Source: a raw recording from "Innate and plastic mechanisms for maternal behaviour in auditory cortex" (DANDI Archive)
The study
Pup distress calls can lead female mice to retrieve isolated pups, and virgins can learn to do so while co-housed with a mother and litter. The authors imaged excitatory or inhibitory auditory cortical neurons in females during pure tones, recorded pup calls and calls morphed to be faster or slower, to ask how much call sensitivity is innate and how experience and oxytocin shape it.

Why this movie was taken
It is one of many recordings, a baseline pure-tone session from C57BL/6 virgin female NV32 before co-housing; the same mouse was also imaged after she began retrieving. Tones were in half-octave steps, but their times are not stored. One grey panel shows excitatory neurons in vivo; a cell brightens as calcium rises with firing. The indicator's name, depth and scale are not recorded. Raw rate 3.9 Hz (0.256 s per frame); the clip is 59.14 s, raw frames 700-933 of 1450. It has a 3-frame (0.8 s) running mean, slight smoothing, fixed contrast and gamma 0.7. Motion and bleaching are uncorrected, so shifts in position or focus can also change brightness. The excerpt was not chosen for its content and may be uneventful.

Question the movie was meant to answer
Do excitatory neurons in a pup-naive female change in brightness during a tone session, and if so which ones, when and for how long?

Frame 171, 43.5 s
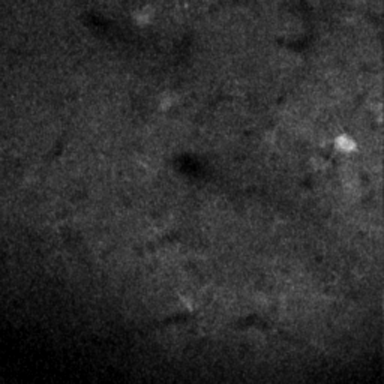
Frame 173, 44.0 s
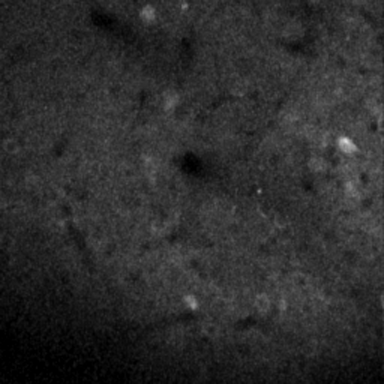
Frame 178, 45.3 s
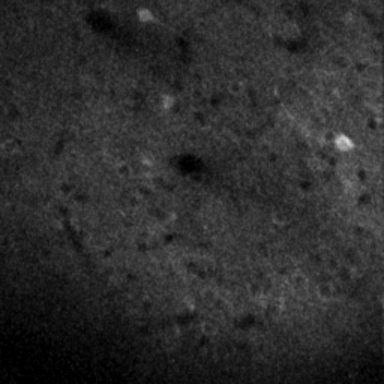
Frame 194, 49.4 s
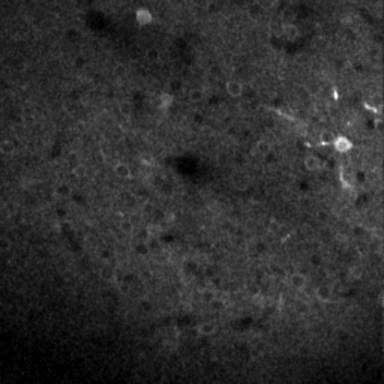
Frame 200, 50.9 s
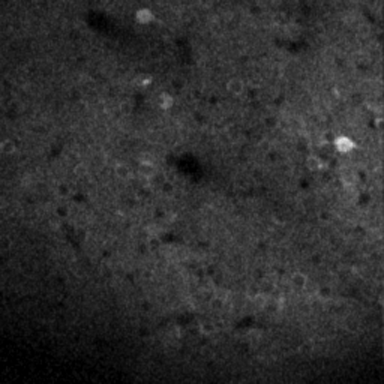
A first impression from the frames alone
The neurite flash reaches a distant segment, so it may be one out-of-plane cell's dendritic event, not the strong soma's. At 49.4 s the inner beaded process, lower branch, upper-left neurite and pieces toward the right edge light together. The close-up also shows a faint diagonal beaded segment far below and to the left of the strong soma, absent at 48.9 and 50.7 s, which the notes do not mention. Rings and dark gaps hold their outlines, and the strong soma changes by only about 5% without display saturation. Scattered co-active pieces with a nearly unchanged visible soma could be the tuft or oblique branches of a deeper pyramidal cell passing through the section, for example a dendritic calcium spike. That is a guess. The steady soma would then be a bystander, which explains its silence more simply than a sensor at its limit. A wide volley of axons is another possibility.

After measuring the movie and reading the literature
Dendrite flash around a bright, silent cell body
For under a second, eight scattered pieces of nerve fibre, one of them far away, brightened together around a bright cell body that did not measurably change; they are more likely than not that cell's own branches, but the recording cannot prove it.

Ownership of these neurites cannot be settled: no depth stack exists, the event happens once in 232 of 1,450 frames, and my stricter geometry test falls short of significance.

The observation itself holds. At 49.4 s eight pieces brighten against none or one in quiet windows. Seven of eight peak in the same frame, including a beaded segment 107 px from the strong soma. Frames 192-196 shift by at most 0.1 px, and the soma is not clipped. A chance flash at that moment has a probability of 0.17 anywhere in the field or 0.04 near the soma.

Whose processes are they? The first reader proposed an out-of-plane cell with the soma as bystander. Seven pieces with usable axes converge on the soma (p about 0.01), and 6 of 8 pass within 18 px of its centre, 3 within 2 px. The left process is lit up to the soma's edge. The same test finds the parent cell where we can see one fire, p=0.002 and 0.008. But two pieces, the right-edge and the distant one, miss by about 40 px or more. With the five clearly elongated pieces alone, p is 0.06 and the best point lies some 50 px below the soma; dropping one inner or lower piece also moves it. Another movie has scattered pieces with no matching bright soma among three tried. I therefore put ownership by the soma at about 60% and an out-of-plane cell at 25%. The first interpretation is not favoured, but not refuted.

Why the soma is flat is untested. It changed by 79+-144 units on 5,355 while dendrites gained up to about 2,200. In the top cell, dendrites lit with a large soma rise in both events examined. A non-reporting indicator is my inference: this is the brightest steady soma, with a centre/rim ratio around the published nucleus-filled cutoff, though blur inflates that ratio. A dendrite-only event is possible; such events are rare in L2/3 (PMC6821494).

Could processing have made it? The running mean stretches any one-frame change to three and limits synchrony to about a raw frame. Smoothing may help the left process appear to touch the soma. A single optical section makes connected branches look isolated, which is enough to explain the distant piece if it belongs. The excerpt hides recurrence. None of these would create eight bright pieces.

PMC6821494 is the nearest paper opened. What remains is one further example of a known kind: a multi-piece dendritic flash next to a bright cell body that shows nothing.

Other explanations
1. Branches of one out-of-plane cell, the first reader's reading, about 25%. For: soma flat; five-piece convergence lies 40-50 px below the soma, p for the soma only 0.06; 15980975 frame 78 shows that scattered pieces with no matching bright soma do occur in this dataset (1 event). Against: seven-piece fit falls on the soma; lit process ends at its edge. Not refuted.
2. The soma's own dendrites in a dendrite-only regenerative event, about 12%. For: soma +79+-144. Against: all visible branches peak together, as with back-propagation; non-global events are rare in L2/3 dendrites (PMC6821494); the top cell's dendrites lit with large soma rises in both events examined.
3. Several unrelated axons or dendrites, about 13%. For: beads, two of eight misaligned, two decaying faster. Against: common peak frame, partial convergence.
4. Motion, focus or display artefact, <2%.
Separate question: the distant segment joining by chance, about 10%; the calculated rate is 0.04-0.17.

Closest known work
Nearest, PMC6821494 (opened, passages): soma and up to 300 um of dendrite imaged in motor cortex; most dendritic transients coincide with global events. Same: several branches active together. Differs: reference soma or trunk known and responsive; ownership traced in 3D.
PMC6974354 (opened, passages): V1 layer 5; with single spikes dendritic calcium can be detected without somatic calcium. Differs: here several-fold dendritic rises and uncertain ownership.
PMC9699699 (opened, passages): nucleus-filled GCaMP neurons respond less. Differs: passages read do not compare soma and dendrites of one cell; our indicator is unknown.
PMC6664352 (opened, passages): review of dendritic calcium signals. PMC9233502 (opened, passages): auditory cortex L2/3 dendrites traced to somata.
Left as new: only one more example, a multi-piece flash beside a bright flat soma; no new principle.

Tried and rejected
Travelling wave: no order can be claimed; except for the diffuse late piece, differences are below about one raw frame. Recurrence: 0 repeats of the set in this clip; a differently oriented, partly overlapping process near the lower piece was active alone in frames 1-12 and near 28-34. Background correlation between pieces outside the event: near zero, neither joins nor separates them. Focus excursions (frames 153-185) as a makeshift depth stack: frames 177-181 show a faint neurite toward the soma, but it does not overlap the event's upper-left piece. Stricter geometry and leave-one-out tests weakened the ownership claim.

